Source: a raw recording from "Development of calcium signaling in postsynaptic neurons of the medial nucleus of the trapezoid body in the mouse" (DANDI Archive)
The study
The authors image calcium in neurons of the medial nucleus of the trapezoid body (MNTB), an auditory brainstem relay driven by the calyx of Held, in slices from mice aged one day to three weeks, spanning hearing onset at about day 12. Transmitter receptor agonists or trains of electrical stimuli are given.

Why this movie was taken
It is one recording of many, made to compare calcium signalling through each receptor type across ages. Here NMDA, agonist of NMDA-type glutamate receptors, is applied to a slice from a postnatal day 21 mouse, sex not recorded. The date in the acquisition name does not fit the birth date, and the subject id is shared with a day 7 recording, so some labels are uncertain. Left: widefield GCaMP fluorescence (brighter when calcium rises), fixed contrast, not corrected for bleaching. Right: dF/F against the first 40 s, roughly corrected for bleaching; dark grey is no change, black -2.1%, white +6.4%. Paired light and dark edges there suggest movement; bands or uniform shifts may be optical. 199 frames, about 3 s apart, 0 to 595 s; pixels binned 3x3, no motion correction. Drug time, dose and scale are not recorded. No labels identify individual structures.

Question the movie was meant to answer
Does calcium change in MNTB cells during NMDA application at this age, and if so when, where and for how long?

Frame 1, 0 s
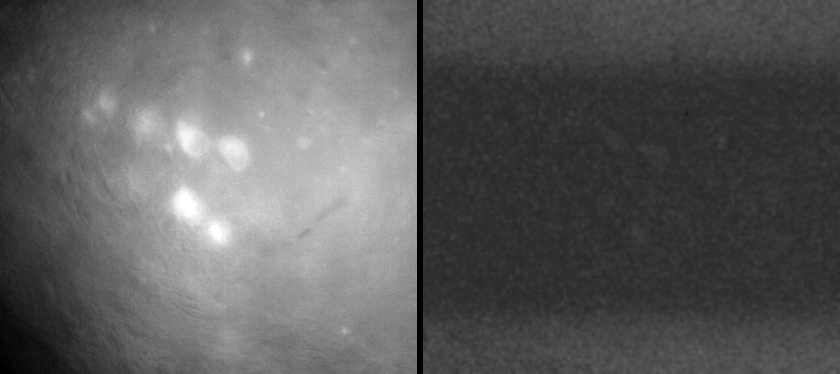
The MNTB's principal neurons are round relay cells with few, short dendrites, each normally driven by one giant glutamatergic terminal, the calyx of Held, and they pass precisely timed glycinergic inhibition to other auditory nuclei. Four strongly fluorescent, compact cell bodies sit in a cluster here, with fainter, blurred ones beside them that probably lie deeper; their size and rounded form fit principal neurons, though nothing labels them as such. The two upper bright somata show some internal structure, perhaps cytoplasmic GCaMP around a dimmer nucleus. Resting brightness mixes indicator expression, focus and calcium, so the brightest cells need not hold the most calcium.

NMDA receptors admit calcium when glutamate-site agonist and co-agonist are bound and depolarization relieves magnesium block; at rest in physiological magnesium, those of MNTB neurons are largely blocked [PMC5541344]. Earlier studies disagree on maturation: one title reports a developmental fall in NMDA receptor expression at this synapse, another NMDA currents maintained but faster in mouse and rat auditory brainstem [both listed in PMC5541344]. A weak response at day 21, if the age label is right, is therefore possible but not assured. Voltage-gated channels and internal stores could add to any rise.

For now the cells appear to be at baseline: dF/F is near zero across the cluster, with only faint patches at a few somata. The paler bands cross cells and neuropil alike, so they are optical rather than calcium.

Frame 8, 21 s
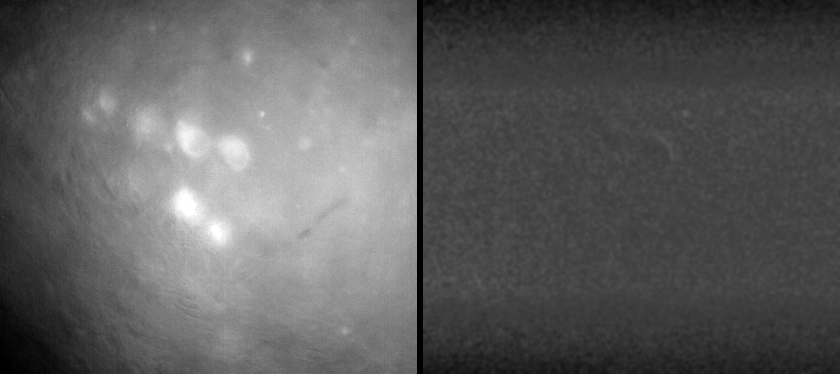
The neurons are still at rest: none of the four bright somata, nor the fainter cells beside them, shows a calcium rise across its whole cell body over these 21 s. The faint somatic patches noted at the start have faded, so they were probably not sustained calcium signals.

What remains is a thin pale arc along one margin of the upper soma farther from the faint cells, and a slight brightening of a tiny punctum nearby. Calcium entering through NMDA receptors would be expected to spread through a compact soma within a 3 s frame, so a rim this thin more likely reflects a small tissue or focus shift. A local signal at the cell's edge, where the calyx would contact it, cannot be excluded, but no terminal is labelled.

Either NMDA has not reached these cells or they have not detectably responded; this interval also lies within the dF/F baseline, which would mute a slow change.

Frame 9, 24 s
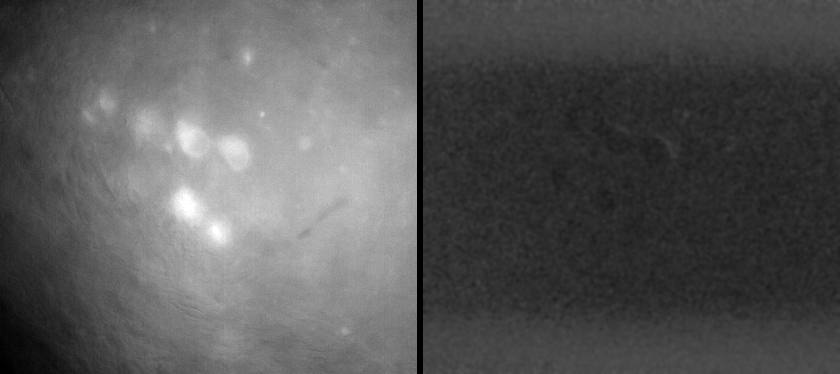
The neurons remain at rest over these 3 s: no soma gains GCaMP signal relative to the tissue around it, so there is still no sign of NMDA-driven calcium entry. The dF/F drop through the middle of the field takes in cells and neuropil alike with no regard for anatomy, so it is a shift in illumination or detection rather than calcium being cleared.

The thin rim noted earlier persists on the upper soma, and a fainter one now shows on the same side of its upper neighbour, with the cell interiors no brighter, perhaps slightly darker. Two cells brightening along matching edges fits a small drift of the slice better than calcium entering each cell, and weakens the idea of a local signal at a calyx contact. Solution flow or slow settling of the slice could probably cause such drift. The absence of a response says little about receptor function until NMDA is known to have arrived.

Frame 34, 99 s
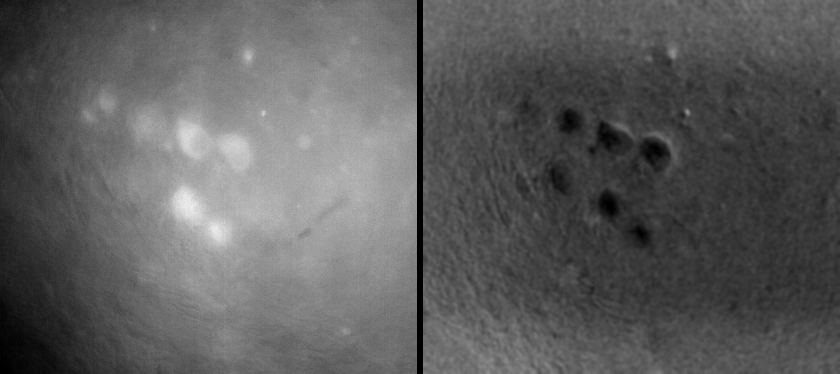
The neurons still show no NMDA-driven calcium rise; instead, GCaMP signal falls gradually in all four bright somata and at least two fainter neighbours. The slight interior dimming suspected at 24 s is now clear: it is visible by 36 s and deepens steadily, leaving the somata about 1% below surrounding neuropil by 99 s.

Calcium extrusion below rest could lower GCaMP fluorescence, but a slow, shared decline already under way within the baseline, with no preceding rise, more probably reflects somatic indicator bleaching faster than the correction allows, plus a focus change. The slice is also stretching a little: fibre-like texture emerges in the neuropil, and the upper pair has shifted up to a twentieth of a soma width away from the lower pair, which has barely moved. That accounts for the bright rims on the upper somata's leading edges. Cell swelling could dilute the indicator, but the one-sided rims give it little support.

A small NMDA response could be hidden beneath this decline.

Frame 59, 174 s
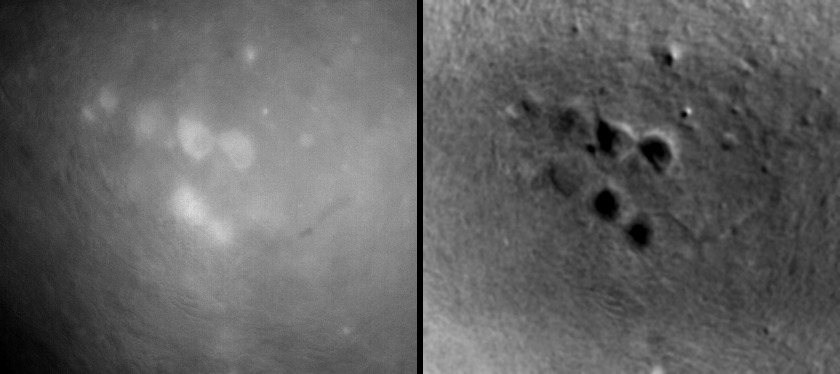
The neurons still show no somatic calcium rise that could be attributed to NMDA. The cells no longer change at one rate: GCaMP signal keeps falling in all four bright somata, fastest in the lower pair, where the outer cell is now about 3% below neuropil, while the faint neighbour left of the upper pair holds its level.

Uniform bleaching would not produce that split, so tissue movement through focus now looks more important than the bleaching favoured at 99 s. The lower somata blur into one another and gain pale surrounds as their centres darken, as if their light were spreading out of focus. The upper pair keeps crisp margins, with bright rims on one side and darkening on the other, which fits displacement. The slice is probably tilting or deforming, perhaps from settling or swelling, though swelling is not measured here.

From 126 to about 140 s the whole field dims by 2-3%, evenly in cells and neuropil, and the slice lurches slightly sideways and back over the same seconds. Brightness recovers by 150 s. A dip this uniform, tied to a movement, suggests a mechanical or bath disturbance, such as a change in solution flow, and not calcium clearance.

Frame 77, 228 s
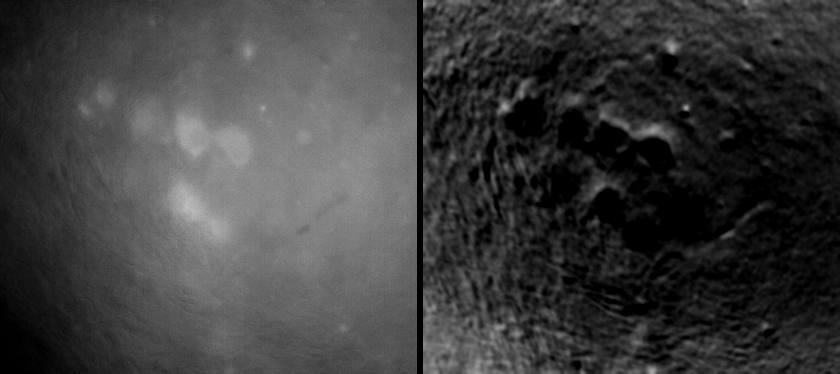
One probably deeper neuron, a soft bright patch beside the lower pair, rapidly loses its GCaMP signal. It is steady until about 200 s, then falls along a smooth curve, half gone by 210 s and nearly all of its excess over the neuropil gone by 228 s, with no rise first. A cell already that blurred should not disappear through a small focus change, its light does not spread into a paler surround, and its neighbours do not drop with it. The likeliest reading is that its membrane failed and the indicator leaked out; other recordings of this set show cells going dark just as suddenly, including before any agonist response. Rapid calcium clearance from a high resting level remains possible.

The tissue is also deforming faster, and no soma shows a calcium rise. From about 192 s fibre-like texture strengthens beside and below the cluster. From 174 to 228 s the cells shift together by about a tenth of a soma width, away from the lower pair's side, while the tissue left of the cluster slides farther, so the slice stretches. GCaMP signal falls further in the bright somata and the faint neighbours.

In other brain slices, strong NMDA receptor activation can swell cells and change light scattering. That could be starting here, but calcium entry would be expected first, so a flow change or settling remains as likely.

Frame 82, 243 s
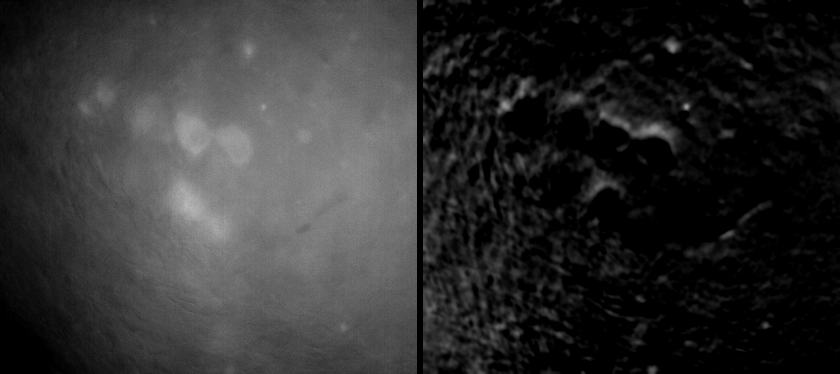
The slice keeps deforming, and no soma shows a calcium rise. The bright rims along the upper margins of the upper pair and of one lower soma broaden slightly while the cell interiors stay dark, so the cells are still being displaced or moved through focus rather than filling with calcium. In the raw fluorescence, the upper pair stays better defined than the blurred lower pair, which supports tilting or uneven deformation over a uniform sinking of the slice.

The hazy cell beside the lower pair has lost almost all its excess signal, and the loss is levelling off, as expected when a leaking cell has emptied.

Neuropil and cells also dim together, by about 0.2% per frame. The sharp dips at 237 and 243 s are confined to the field margins and leave the cluster's level almost unchanged, so they are optical. The slower decline may come from bleaching, focus or altered light scattering in swelling tissue, but these frames cannot separate those. With much of the cluster below the display floor of the dF/F view, a small NMDA response in the somata is hard to see there.

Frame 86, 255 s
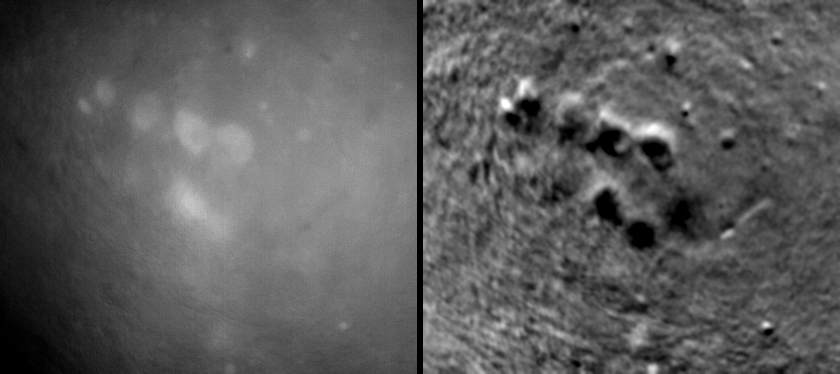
The bright neurons still show no whole-soma calcium rise, while the slice keeps moving around them, now by about 1.5 px in 12 s, faster than before. Between 243 and 255 s, dF/F recovers by about 2.4% across neuropil and cells together, steeply at first. A recovery this even across the tissue is better explained by illumination or detection than by calcium entering cells, though widefield imaging cannot wholly exclude a diffuse signal from deep cells and processes.

The bright somata remain dark relative to the recovered neuropil. The small neighbours, one lower soma and the upper outer soma regain about 0.3-0.5% on the neuropil, while the lower outer soma loses about as much. Opposite changes during the fastest movement fit cells entering and leaving focus; over the upper pair as a whole, total light does not rise. The light and dark edges of the small cells and the reversed edges of the dark, capillary-like structure show all are shifting in the direction from the lower pair toward the upper pair. In the raw fluorescence the punctum and dark structure also fade, so they are probably leaving focus.

Pale crescents inside the upper somata follow their edges and emerge as the whole field lightens, so they are weak evidence for calcium. Swelling could drive the movement, but so could settling or flow.

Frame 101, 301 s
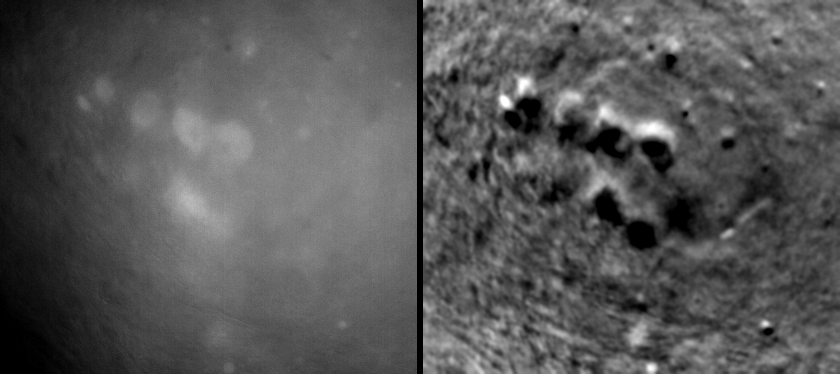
The neurons still show no whole-soma calcium rise as the slice's deformation slows. From 255 to 301 s the cells shift a further 2 px, about a twentieth of a soma width, mostly before 270 s and hardly at all after 285 s, without springing back. A plateau suits a slice that has settled, or swelling that has reached a new balance; a brief flow disturbance would be expected to reverse.

A second hazy, probably deeper cell, near the far end of the capillary-like structure, loses about 0.7% of local signal over these 46 s while the surrounding neuropil does not. The first hazy cell stays dark although the slice has moved on through focus, so it has probably lost its indicator for good. The second cell may be leaking too, but its slower fall during movement makes that less certain.

Cells and neuropil brighten together until about 270 s and darken by 301 s, which is probably optical. The pale crescents inside the upper somata fade with that darkening, further weakening them as calcium signals. With movement this slow, a sizeable new calcium transient should have been easier to see, yet none appears.

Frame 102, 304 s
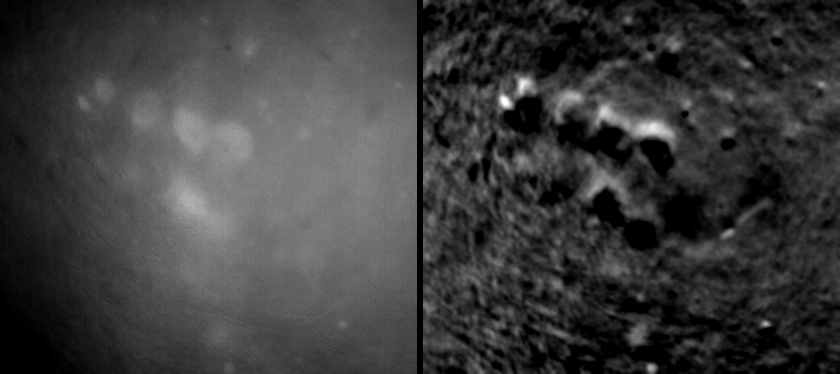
The neurons show no calcium rise over these 3 s, and the slice holds its displaced position: the somata and small cells stay in place, and the bright rims along the upper pair keep their shape. GCaMP signal instead drops in cells and neuropil together, extending the darkening already seen at 301 s. A fall this fast, reaching the edges of the field far from the cluster, is probably a change in illumination or detection. Calcium clearance would need a preceding rise, and none was seen.

The dark areas around the somata, the hazy patch and the far small cells look larger, but probably because more of their surroundings has fallen below the display floor. They are therefore not evidence of cell swelling; in the raw fluorescence the somata keep their outlines. With still more tissue below the floor, a weak NMDA response would be even harder to see in this frame.

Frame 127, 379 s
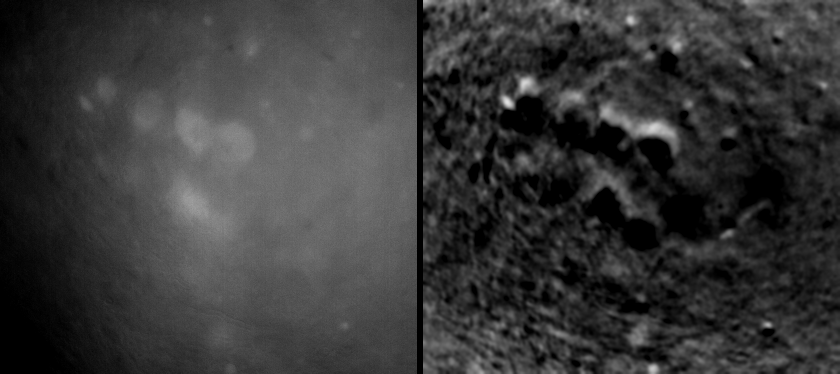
The neurons still show no whole-soma calcium rise over these 75 s. The drop at 304 s recovers quickly only at the field margins; cells and neuropil in the middle stay lower and then darken slowly together, reaching a plateau from about 340 s. A single-frame dip at 367 s touches only the margins and is optical.

Much of the apparent growth of the dark areas comes from this shared fading, which carries more tissue below the display floor. Measured against neighbouring neuropil, the hazy cell beside the lower pair does not change, so its earlier loss is stable and not a slow ebb of calcium. The second hazy area, near the far end of the capillary-like structure, loses only a little more and levels off by about 340 s. The faint neighbour of the upper pair slips by about 0.2%, which fits bleaching or focus.

The slice has not settled completely, as suggested at 301 s. It creeps sideways by about 2 px, a twentieth of a soma width, away from the faint neighbours, and the bright rim wraps farther down the outer side of the upper outer soma. That motion again gives edge signals without calcium entry, though a small NMDA response remains hard to see in the darkest somata.

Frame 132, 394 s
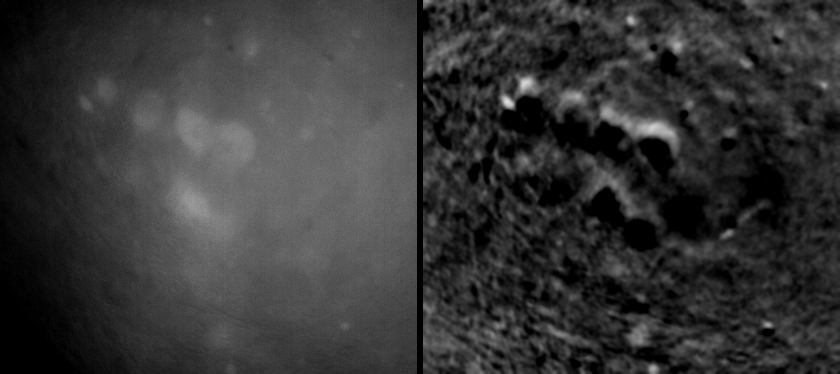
The neurons did not visibly change over these 15 s: no soma or faint neighbour gains GCaMP signal, and the small fluctuations in tissue brightness, including a slight dimming on the side of the field beyond the lower pair by 394 s, cross cells and neuropil together and so are probably optical.

The slice is also nearly still. The bright rims on the upper pair, the light and dark edges of the small cells and the pale edge of the capillary-like structure keep their place and width, so the drift seen up to 379 s is either paused or too slow to show in this interval. With motion this small, a brisk calcium rise well above the flicker should have stood out in any soma not already below the display floor. Its absence argues against a large new NMDA response now, but not against a weak one, or against NMDA having not yet arrived.

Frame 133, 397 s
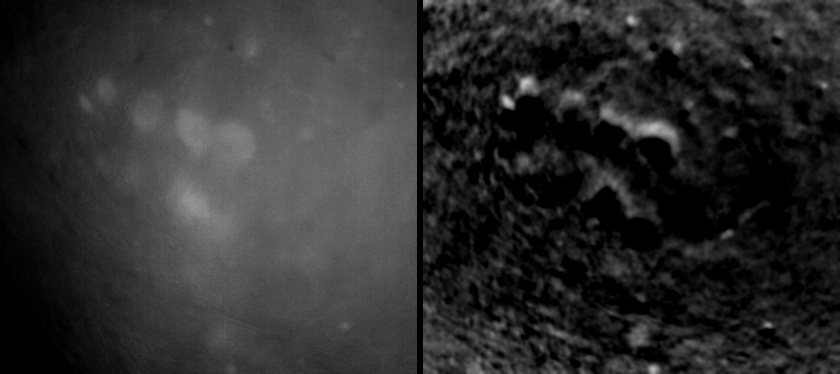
The neurons show no calcium rise over these 3 s, and the slice stays still: the bright rims along the upper pair, the light and dark edges of the small cells and the pale edge of the capillary-like structure keep their place and shape. GCaMP signal instead drops by about 0.8% in somata, small cells and neuropil together, evenly over the middle of the field.

A loss this quick and widespread, with no rise before it and no cell outline respected, is probably another optical dip like the sudden one at 304 s. The hazy, probably deeper cells now merge with their surroundings because the neuropil has joined them below the display floor, so their apparent enlargement is not evidence of swelling or of calcium leaving more cells. A weak NMDA response would be especially hard to see in this frame.

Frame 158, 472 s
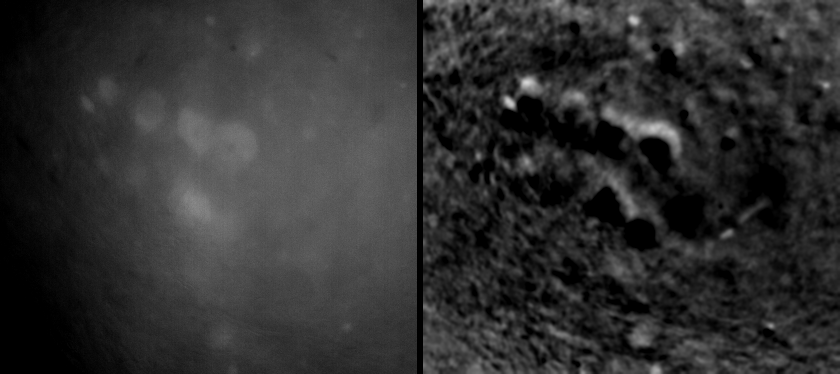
The neurons still show no whole-soma calcium rise over these 75 s, and the dip at 397 s has reversed by about 406 s in cells and neuropil alike, which supports an optical cause.

As the neuropil recovers, the hazy, probably deeper cells beyond the lower pair stand out again as separate rounded dark areas, so their merging was indeed the display floor and not swelling. Their level against nearby neuropil does not change, so the signal they lost earlier has not returned: a focus shift or calcium clearance might reverse, whereas indicator that has leaked away would not. A faint small cell on the outer side of the upper pair loses its pale cap and becomes a compact dark disc. Losing focus or bleaching explains this better than calcium clearance, since no rise came first.

The oval patch left of the lower pair looks paler in places, but followed with the drifting tissue it does not recover, so this is displacement and not an NMDA response. The upper cells creep about 2 px sideways, away from the faint neighbours, so the slice is still drifting. Weak responses in the darkest somata remain hard to detect.

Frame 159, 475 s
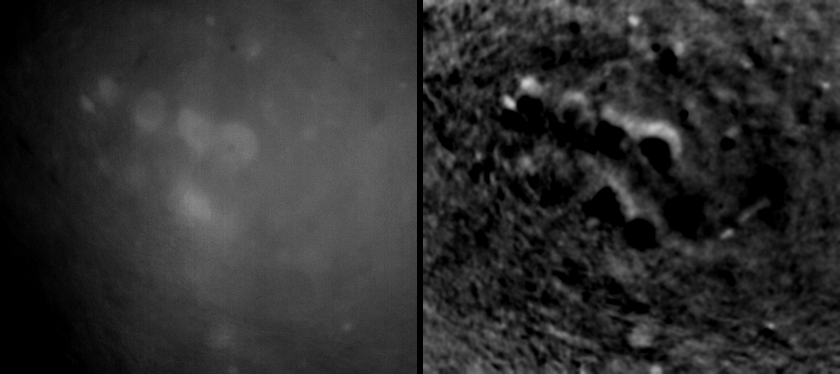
The neurons did not visibly respond over these 3 s: no soma or faint neighbour gains GCaMP signal, and the slice is still, with the rims of the upper pair and the caps of the small cells beyond the faint neighbours keeping their place and shape. Cells and neuropil dim slightly together, by about 0.1%, within the flicker seen before and without following any cell's outline, so this is probably optical rather than calcium clearance.

Bath-applied NMDA usually acts for tens of seconds or longer, so a strong response should have outlasted such brief dips. If NMDA has arrived, magnesium block in cells near rest, or few remaining receptors, could keep calcium entry small. Neither is measured here, and a weak rise in somata below the display floor would still be hidden.

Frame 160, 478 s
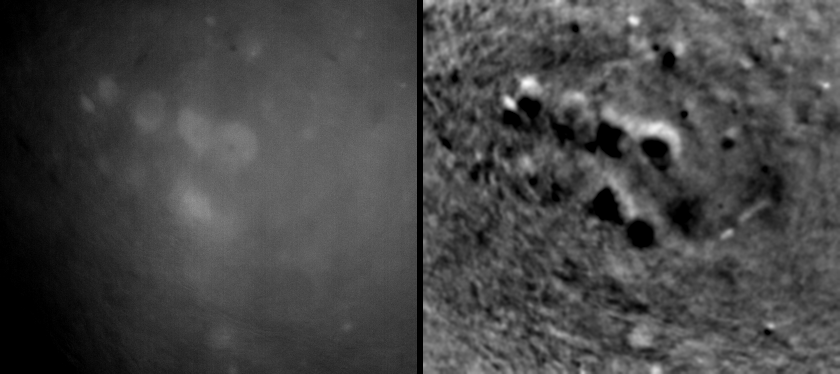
The neurons still show no NMDA response of their own. GCaMP signal rises over these 3 s in cells and neuropil together, out to the edges of the field, while the brightest somata stay well below their surroundings. NMDA could raise calcium in neuropil processes as well as somata, but a single step this even, with no somatic preference, more probably reflects illumination or detection, like the earlier recoveries. The rims of the upper pair and the pale edge of the capillary-like structure keep their place, so the slice is not moving visibly.

The lift does reveal how the cells have lost signal. The hazy cells beyond the lower pair shrink to soft-edged dark cores, as expected of blurred, probably deeper cells with a modest loss, whereas one lower soma stays a crisp dark disc. The apparent shrinkage is therefore not a change in cell size or calcium. Small responses in the darkest somata remain hidden.

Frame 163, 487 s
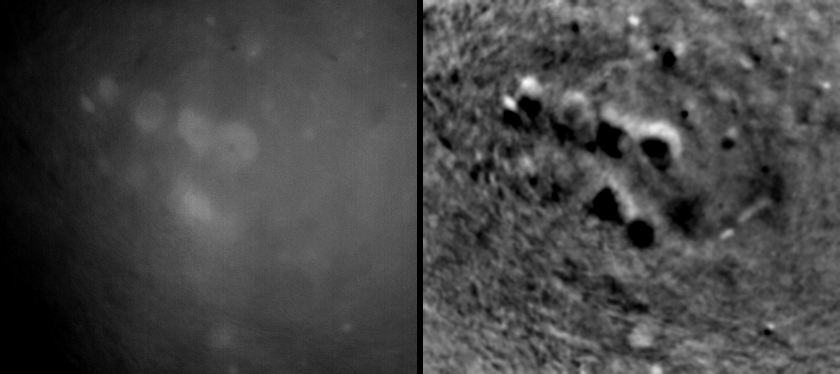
The neurons did not visibly respond over these 9 s: no soma or faint neighbour gains GCaMP signal, and the neuropil shows no local rise. The level reached at 478 s holds across the middle of the field. The one local change is a faint loss beginning in a rounded area below the lower pair, still only a few tenths of a percent by 487 s. It does not spare or follow the whole tissue as the optical flicker does, so it may belong to a deeper cell, but it is too small yet to interpret.

The slice is also nearly still, with the rims of the upper pair, the pale strip beside the lower pair and the edge of the capillary-like structure all keeping their place. A brisk, large NMDA response should therefore have been visible in the fainter cells above the display floor, though not necessarily in the darkest somata. The crisp disc noted at 478 s deserves caution, because clipping at that floor sharpens its edge, so it says little about that soma's depth or focus.

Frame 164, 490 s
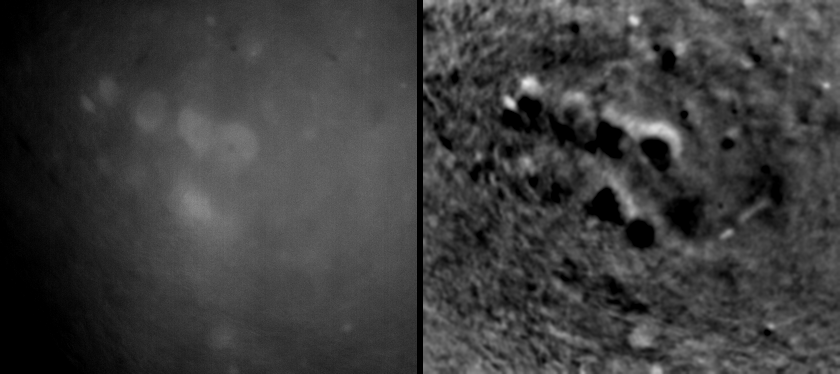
The neurons show no calcium rise over these 3 s. GCaMP signal instead falls by a similar small amount, about 0.5%, in cells, neuropil and even the bright displacement rims, undoing about a third of the lift seen at 478 s. Calcium extrusion would be expected to differ between somata and neuropil and to follow a rise, so this even step is probably another change in illumination or detection. The area below the lower pair falls slightly more than its surroundings, continuing the local loss that began by 487 s.

The hazy, probably deeper cell beside the lower pair looks larger again, just as it looked smaller when the field brightened. Its apparent size therefore tracks the background against the display floor, not swelling or calcium. The slice is still: the upper pair's rims and the two pale segments along the capillary-like structure keep their place. A weak response in the darkest somata would remain hard to see.

